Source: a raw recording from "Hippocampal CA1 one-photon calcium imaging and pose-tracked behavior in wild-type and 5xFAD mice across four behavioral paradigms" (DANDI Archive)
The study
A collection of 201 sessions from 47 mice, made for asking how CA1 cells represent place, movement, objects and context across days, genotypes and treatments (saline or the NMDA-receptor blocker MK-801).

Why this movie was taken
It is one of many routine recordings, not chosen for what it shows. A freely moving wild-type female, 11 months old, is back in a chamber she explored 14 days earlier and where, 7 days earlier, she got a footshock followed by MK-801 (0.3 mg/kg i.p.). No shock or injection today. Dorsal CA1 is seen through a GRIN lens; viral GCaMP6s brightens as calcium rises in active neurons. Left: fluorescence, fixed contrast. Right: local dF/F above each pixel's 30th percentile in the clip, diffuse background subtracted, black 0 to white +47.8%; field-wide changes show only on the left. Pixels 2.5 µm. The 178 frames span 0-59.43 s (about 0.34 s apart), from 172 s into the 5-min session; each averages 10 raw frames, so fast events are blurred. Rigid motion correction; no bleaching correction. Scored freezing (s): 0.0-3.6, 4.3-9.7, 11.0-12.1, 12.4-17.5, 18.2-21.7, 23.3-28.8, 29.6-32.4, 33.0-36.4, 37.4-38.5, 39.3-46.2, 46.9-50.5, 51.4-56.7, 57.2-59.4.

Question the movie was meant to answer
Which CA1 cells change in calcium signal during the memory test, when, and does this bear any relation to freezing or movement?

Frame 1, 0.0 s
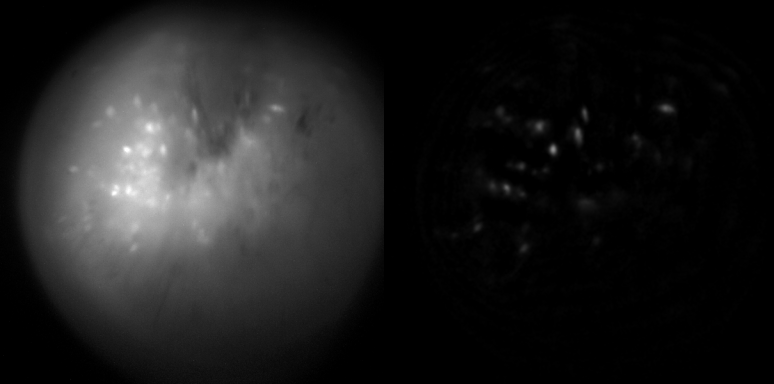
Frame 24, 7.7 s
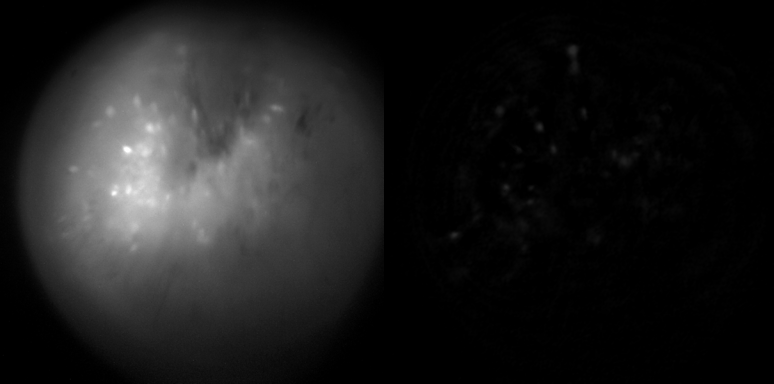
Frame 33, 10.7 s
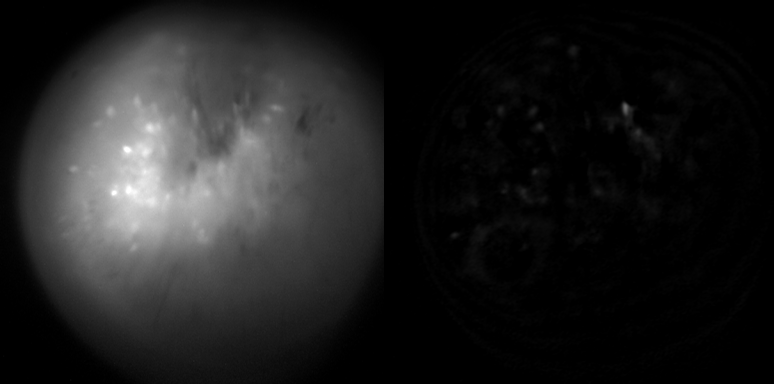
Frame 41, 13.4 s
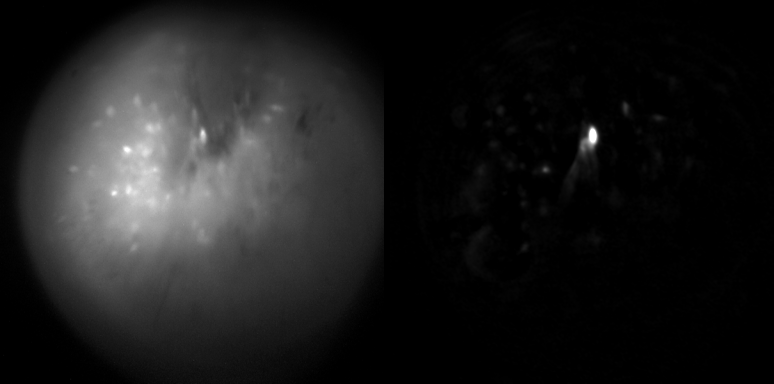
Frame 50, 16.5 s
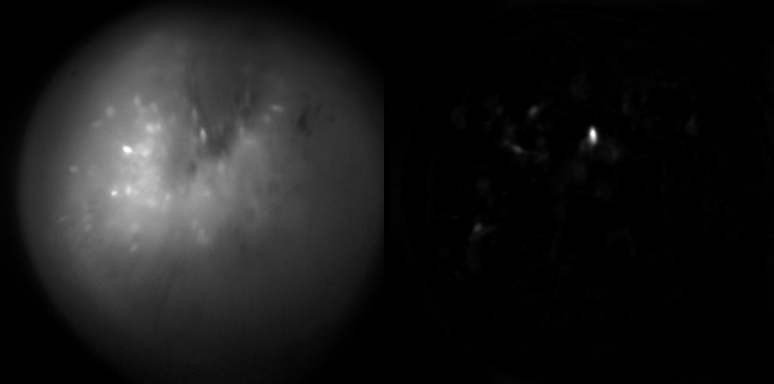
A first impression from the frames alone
The cell set active at clip start is largely rebuilt half a minute later. The notes describe turnover but not a return. In the close-ups, the upper and lower vessel-side somata, the compact cell, the lower-left cell and the far-flank neuron are all raised at 0.0 s. All five sites are bright together again at 41.3-45.7 s, at matching positions. A sixth site bright at 0.0-1.7 s bursts at 48.7-49.0 s. In between (about 10-32 s) most of these sites are weak or dark, apart from brief events such as the far-flank one at 26.9 s, while other cells take turns. The later set assembles one cell at a time over about 8 s and overlaps partly because decays are slow, so this may be recurrence of a slow ensemble rather than synchronous firing. She mostly freezes in both periods, so freezing alone does not explain it. Inference: a recurring internal state, a remembered place or view where she stops, or simply a few highly excitable, strongly expressing cells that dominate any sample. Bleaching is a poor explanation, because the early signals are selective and several fade within seconds.

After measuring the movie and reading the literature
Early-active brain cells return together within seventeen seconds
In one mouse mostly freezing in a chamber where it had been shocked, 6 of the 8 memory-area cells glowing most strongly when the clip began fired again 33 to 50 seconds later, against 2 of 59 other cells, but this happened once and its cause could not be tested.

What cannot be tested comes first: whether she was in the same place, facing the same way, or in the same internal state, and whether the pattern recurs in the rest of the five-minute session. The clip holds one recurrence in one mouse.

The observation stands. Of 67 sites, 8 were above 8% at the start. Six of these fired again at 33-50 s, against 2 of 59 others, one of which may be the halo of a counted cell. The reader's upper, compact, lower-left and flank cells are clear; the lower cell returns weakly and the sixth joins only at 48.3 s. Footprints match, and motion is at most 0.15 px.

The excerpt shapes what we see. The start signal is mostly decay from events before the clip, so how the first set formed is unseen; one strong starter, (166,209), rises at 0.3 s. Slow decay and ten-frame averaging make staggered onsets look simultaneous, and hide order below 0.34 s. The per-clip baseline and display limits clip weak and strong values, but raw fluorescence shows the same events. None of these would choose the same cells twice.

Is it more than busy cells firing again? Permuting start labels only among cells with later events, and scanning every window, favours regrouping over 17 s (p = 0.0005-0.016 in six of eight settings, about 0.1 in two), but not over 10 s (p = 0.12-0.43). A cruder count was negative (p = 0.36-0.84). Trace shifts give p = 0.014-0.034, weakening to 0.035-0.154 with equal weights and 0.11 without the compact and lower-left pair. Two of five other movies show a similar return of pattern, both 5xFAD; three do not, including this mouse in the open field. There, upper and flank fired together but lower-left did not, so the set is not a fixed unit.

I had argued for lasting differences in excitability from the open-field match. A control with displaced positions did as well, so I withdraw that evidence. Events gather at breaks in freezing, but equally in start cells (60%) and others (59%), so breaks may help set timing without explaining which cells return.

Slow regrouping is therefore slightly favoured (about 50%) over chance re-firing (about 40%); its cause is inference. The nearest opened paper, PMC7359370, reports correlated ventral CA1 groups at fear retrieval, most outside freezing. What remains new is one stepwise regrouping of dorsal CA1 cells. The part of the record seen does not report it, and no source paper was found.

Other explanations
1. Frequently active cells re-firing by chance: about 40%. For: 7 of 8 start cells have some event over 12% after 12 s against 13 of 59 (p = 0.0006; p = 0.03 at the 4% start threshold; after 15 s, 6 of 8, p = 0.005, or p = 0.08 at 4%); the weak 10 s tests. Against: the 17 s scan. My cross-session support failed its control: the peak-amplitude correlation with the same mouse's open field was 0.57 with a local search, but 0.35 without it, no better than displaced positions (mean 0.32, maximum 0.47). Start amplitude does not predict open-field amplitude (rho = 0.05).

2. A shared place or view as the cause of the re-engagement: untested, within the best explanation. Known place coding in immobility (PMC13400744) makes it plausible.

3. Brief breaks in freezing as the cause: 60% of start-site events fall near breaks (chance 29%, p = 0.043), but so do 59% of other cells' events (p < 0.004), so this cannot explain why these cells return. Flank 33.9 and 37.9, lower 40.6 and sixth site 48.3 s are not within 0.5 s after a break.

4. Motion, bleaching, splicing or different cells: under 3%.

5. Freezing itself: under 5%; it fills the bright and the silent periods alike.

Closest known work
Nearest: PMC7359370 (opened at passages). Correlated ventral CA1 ensembles grow at contextual fear retrieval, most in non-freezing bouts. Same: groups of CA1 cells co-active at retrieval. Different: ventral CA1, coincidence within 1 s, no MK-801. What is left as new here: a single regrouping of dorsal CA1 cells after about 35 s, spread over 17 s.

PMC13400744 (opened at passages): CA1 place cells code location in immobility, some driven at state transitions. Same: CA1 firing in still periods linked to brief behavioural change. Different: head-fixed electrophysiology with measured place, no fear test.

PMC6608968 (opened at passages): dorsal CA1 cells repeatedly activated in trace periods, correlating with freezing. Same: one group repeatedly active. Different: tone-locked trials.

PMC13309282, PMC12173461, PMC12517686, PMC11501041: not opened, abstract openings only; related CA1 ensemble or fear work, no such recurrence in the text seen.

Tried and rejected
- Excitability shown by matching amplitudes in the open field: withdrawn, displaced positions do as well.
- Fixed unit across settings: not supported. In the same mouse's open field, upper (5.0 s) and flank (5.4 s) start together, lower-left at 24.2 s, lower at 6.4, 16.8 and 37.3 s; compact, upper and sixth-site matches rest on offsets of up to 4 px, compact and sixth at the search limit.
- Start amplitude against later peak over all 69 sites: rank value 0.04.
- Plain similarity recurrence across movies: p = 0.03 from 0 s here, but mostly slow drift elsewhere; replaced by dip and return.
- Onsets outside freezing, all cells: here 53% in 18% of frames (p < 1/160); F41 64% in 51% (p = 0.12), or 85% in 58% with one extra frame (p < 1/160); F14 p = 0.006; F26 p = 0.76.
- NOT RUN, data absent: full 5-min session, tracked position and heading, authors' cell footprints and spike inference.

